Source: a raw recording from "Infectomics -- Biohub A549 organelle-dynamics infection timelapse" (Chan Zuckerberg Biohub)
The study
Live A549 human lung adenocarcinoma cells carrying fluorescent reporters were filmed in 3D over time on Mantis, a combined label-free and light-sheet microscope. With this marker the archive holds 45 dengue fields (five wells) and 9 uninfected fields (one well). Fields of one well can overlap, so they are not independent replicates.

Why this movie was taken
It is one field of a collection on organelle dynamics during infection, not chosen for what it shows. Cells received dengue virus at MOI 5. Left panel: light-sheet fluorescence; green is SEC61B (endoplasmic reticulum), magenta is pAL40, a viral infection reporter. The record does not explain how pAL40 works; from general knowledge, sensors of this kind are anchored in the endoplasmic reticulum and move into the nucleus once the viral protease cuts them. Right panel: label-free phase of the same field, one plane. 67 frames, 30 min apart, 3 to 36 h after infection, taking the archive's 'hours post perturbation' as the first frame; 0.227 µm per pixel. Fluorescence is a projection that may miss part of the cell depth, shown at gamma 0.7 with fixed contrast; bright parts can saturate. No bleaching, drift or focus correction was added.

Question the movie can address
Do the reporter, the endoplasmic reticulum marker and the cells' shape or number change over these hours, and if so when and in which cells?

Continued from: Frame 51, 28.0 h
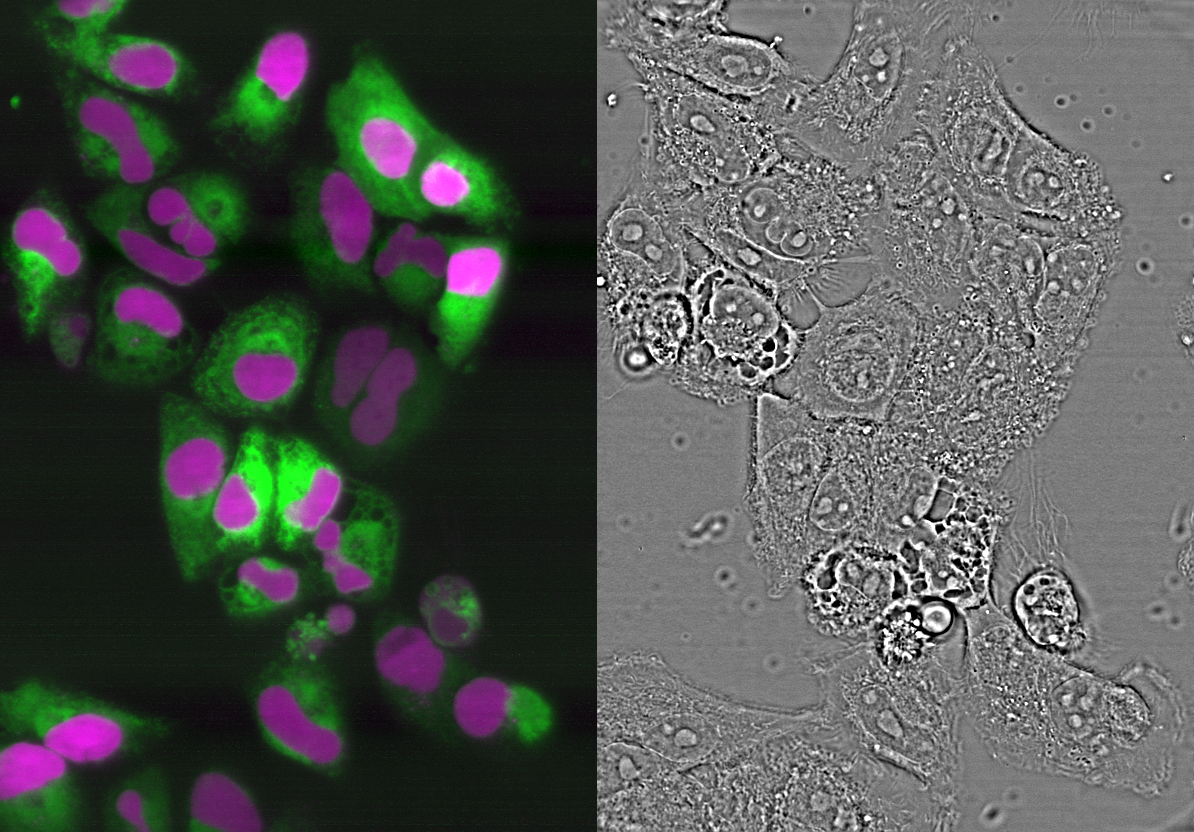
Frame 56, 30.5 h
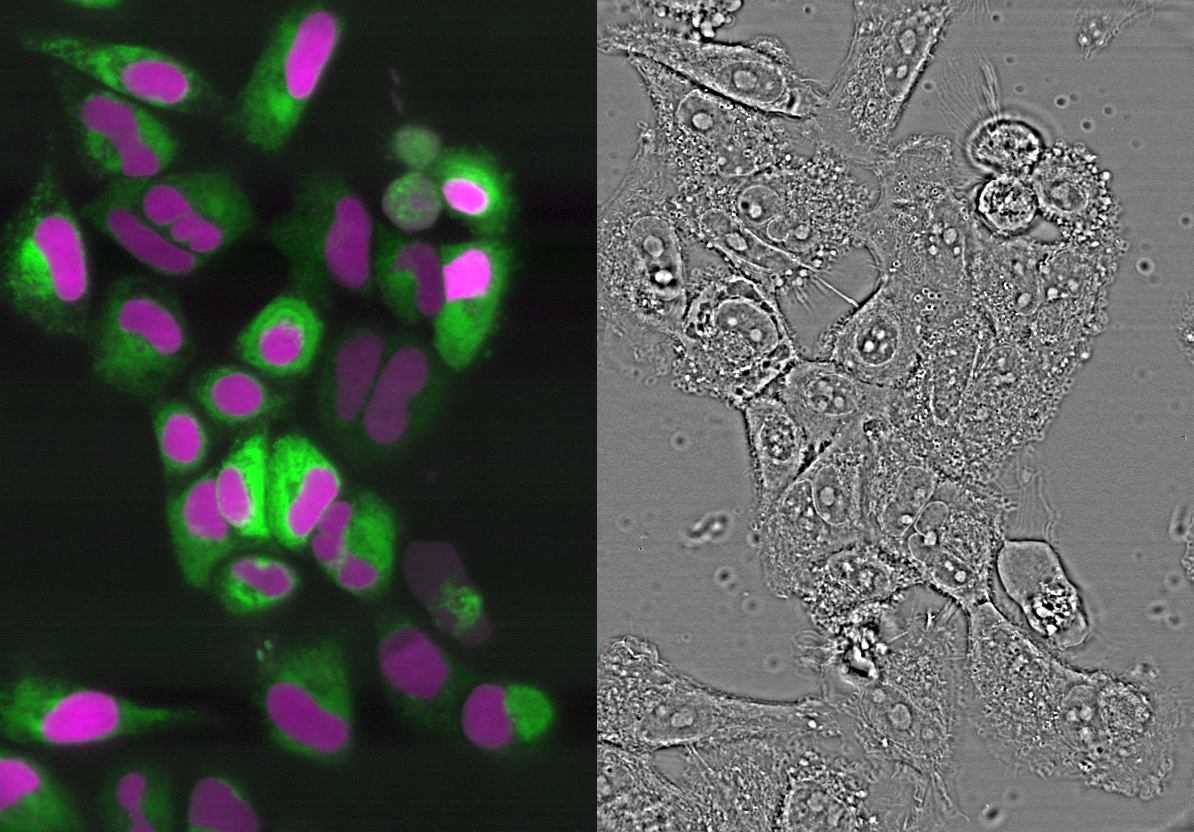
Three more strongly pAL40-positive A549 cells divide, so death in some neighbours has not halted the cell cycle at about 30 h. The large central cell and the one on the outer side of the brightest SEC61B pair are flat at 28.0 h and rounded with dispersed pAL40 at 28.5 h, the central one with a probable metaphase plate. They become four daughters by 29.0 h, and nuclear pAL40 is restored by 29.5 h. Their nuclei stay largely smooth and oval, so post-mitotic lobing is not inevitable. The upper cell of the upper-right pair disperses its reporter at 30.0 h and is two rounded daughters by 30.5 h.

Vacuoles shrink sharply in the cells beside and below the brightest pair and in a left-cluster cell, while SEC61B fills in, again showing reversible swelling. The contracted elongated cell instead balloons into a smooth, pale body with diffuse pAL40 and clumped ER, without a restored nuclear signal. This is probably swelling after membrane failure, strengthening the case for death.

The SEC61B-poor pair stays in interphase, but its nuclear pAL40 has halved since 20 h. The central cell held its signal until it divided, so bleaching alone does not explain the loss; falling sensor production or fragment turnover may contribute.

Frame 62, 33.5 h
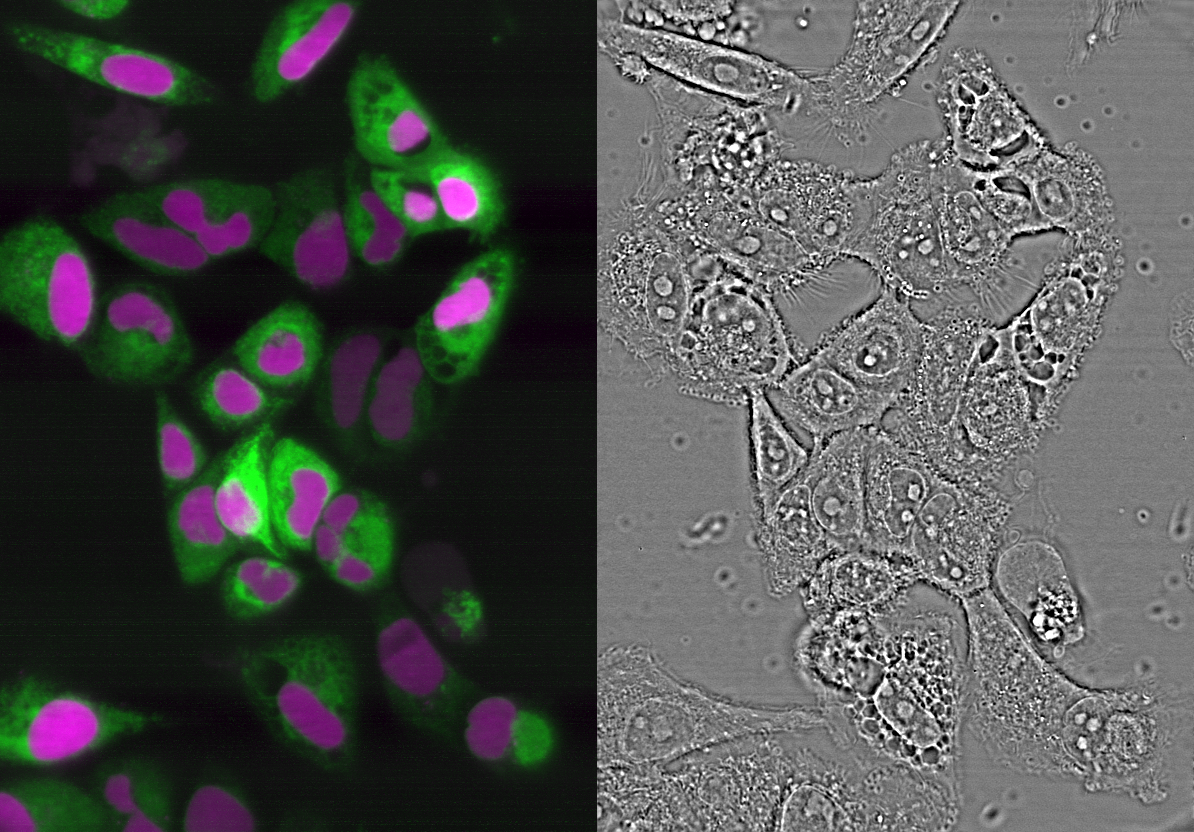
Another A549 cell dies, while vacuolation returns in several survivors. The upper-left cell is flat at 30.5 h. It contracts around a small, angular nucleus that is still pAL40-positive at 31.0 h, then loses most reporter and SEC61B by 31.5 h and becomes a granular remnant. Shrinkage before reporter loss suggests apoptosis-like death followed by membrane failure, though no death marker confirms this. The ballooned cell's residual pAL40 also fades, as expected of leakage.

The upper-right daughters regain nuclear pAL40 and flatten by 31.0 h, but both later develop large vacuoles. The bright cell below them forms a honeycomb from about 31.5 h, its SEC61B outlining the compartments, and a lower-edge cell vacuolates strongly in phase. All keep nuclear pAL40. Late dengue stress is plausible, but swollen endosomes and dilated ER remain indistinguishable.

A marker-free space notches one nucleus of the SEC61B-poor pair by 33.0-33.5 h. Phase places it where the pair meets the vacuolated cell, continuous with a boundary line between the two nuclei. It is therefore more likely a gap opening between neighbouring cells than a vacuole, and it supports two separate daughters. I see no new mitotic entry.

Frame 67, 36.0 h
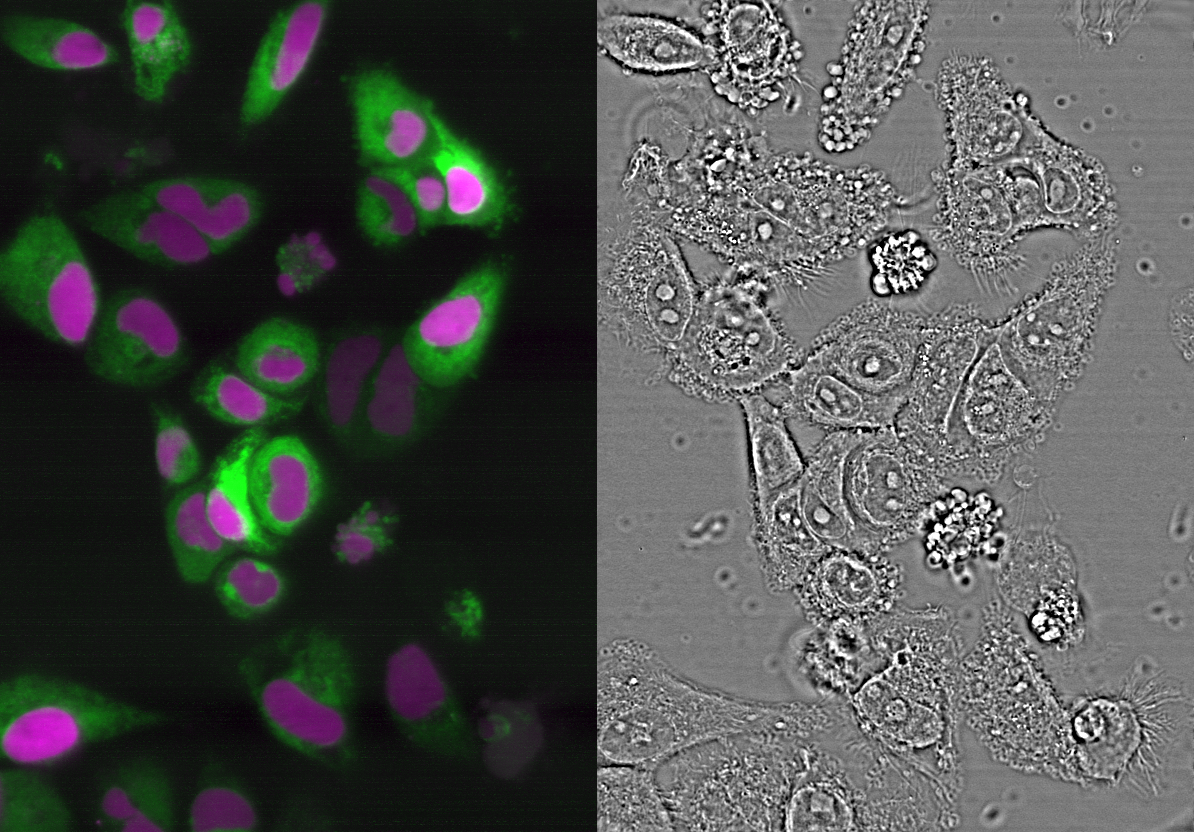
A549 death accelerates while division stays absent. The cell bridging the left cluster and upper-right group, and the cell with the multilobed nucleus beside the brightest pair, are flat at 35.0 h, bleb at 35.5 h and are shrunken clusters of beads by 36.0 h. pAL40 persists in clumps, suggesting apoptosis-like contraction before membranes fully fail. The lower-right cell differs: its ER is compacted beside an intact nucleus at 33.5 h, then at 34.0 h it rounds on retraction fibres and pAL40 disperses. Both markers fade without daughters, which fits early membrane failure or a mitosis that failed.

A vacuolated cell entering at the upper edge blebs and contracts, as its upper-edge neighbour begins blebbing; both keep nuclear pAL40, so their fate is open. Vacuoles shrink in the upper-right cells, the bright cell below them and the lower-edge cell, while the SEC61B-poor pair survives with fading nuclear pAL40.

Overall, pAL40 rises from about 6 h, ER gathers beside nuclei by about 18 h and clear deaths begin about 26 h. Uninfected cells imaged alongside keep dark nuclei and spread to fill most of the field without comparable deaths, so dengue is the likeliest cause of the reporter shift and the late loss of cells.

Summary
Dengue translates its polyprotein at the ER, where the viral NS2B-NS3 protease cuts it. pAL40 probably senses that protease by releasing a fragment that enters nuclei. At 3 h, these A549 cells hold pAL40 mainly in cytoplasmic puncta, as uninfected cells do, with only haze in the nuclei. Nuclear signal rises from about 6 h. Between 11 and 13 h, cytoplasmic pAL40 fades as nuclei brighten, which favours cleavage and import over rising expression alone. The field reaches a plateau at about 15-21 h; some interphase nuclei then lose half or more of their signal while others hold it.

Reporter-positive cells keep dividing, notably at 14-18 h, 23.5 h and 29-30.5 h. Nuclear pAL40 disperses in mitosis and returns soon afterwards, so it also tracks nuclear-envelope integrity. By about 18 h SEC61B gathers into compact patches beside many nuclei. Vacuolation appears in one cell from 8.5 h and spreads after 21.5 h, often reversibly. A cell that collapses at 25.5 h is dying by 26 h. More deaths follow, and by 36 h shrunken remnants lie among surviving cells.

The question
Yes, all three change, and comparison with uninfected fields makes dengue the likeliest cause. pAL40 becomes nuclear in most cells from about 6 h, later in the SEC61B-poor pair and two small neighbours (compare 3.0, 11.0 and 17.5 h). Two other dengue wells show the same shift, whereas three uninfected fields keep dark nuclei to 36 h. In other work a similar sensor starts entering nuclei at about 8 h, and mock cells show no rise (PMC9640912). SEC61B does not increase overall; it dims with or without virus. What differs is its place: it concentrates beside nuclei between about 13 and 19 h in the dengue fields but not in uninfected ones, and is later displaced around vacuoles (25.5 h). Cells round reversibly at mitosis. The area they cover grows from 38% to about 49% of the field by 18 h, then falls to 34% at 36 h through deaths and contraction, whereas uninfected cells reach 65-75%. Strong pAL40 does not predict which cells die. All uninfected fields come from one well, migration across the edges prevents exact counts, and nothing here marks virus directly.

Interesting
1. Cells with strong nuclear pAL40 still divide, up to 30.5 h. I am confident of the divisions, and the controls make infection likely, though not proven cell by cell. Protease activity may not impose an immediate cell-cycle arrest. Tracking lineages with a cell-cycle reporter, then staining for NS3 or double-stranded RNA, with protease-inhibitor and uncleavable-sensor controls, would test this.

2. ER gathers beside nuclei about 10 h after the reporter begins to rise. It could be the perinuclear replication compartments that dengue and Zika build in other work (PMC10754076), or ER massed around the centrosome in cells that have just divided. The concentration is measurable; its identity is not known. Nuclear folding around ER is not specific, because uninfected daughters do it too. Staining for NS3, double-stranded RNA and centrosomes in matched post-mitotic cells would separate these.

3. Large vacuoles grow and shrink, and many cells survive them. They are rare and small in uninfected fields and recur in other dengue wells, so a link to infection is likely. They could be swollen endosomes, macropinosomes or dilated ER, as in Zika-infected cells (PMC6971992). Fluid-phase dextran, endolysosomal and ER-lumen markers and electron microscopy would separate these, alongside PIKfyve activity tests.

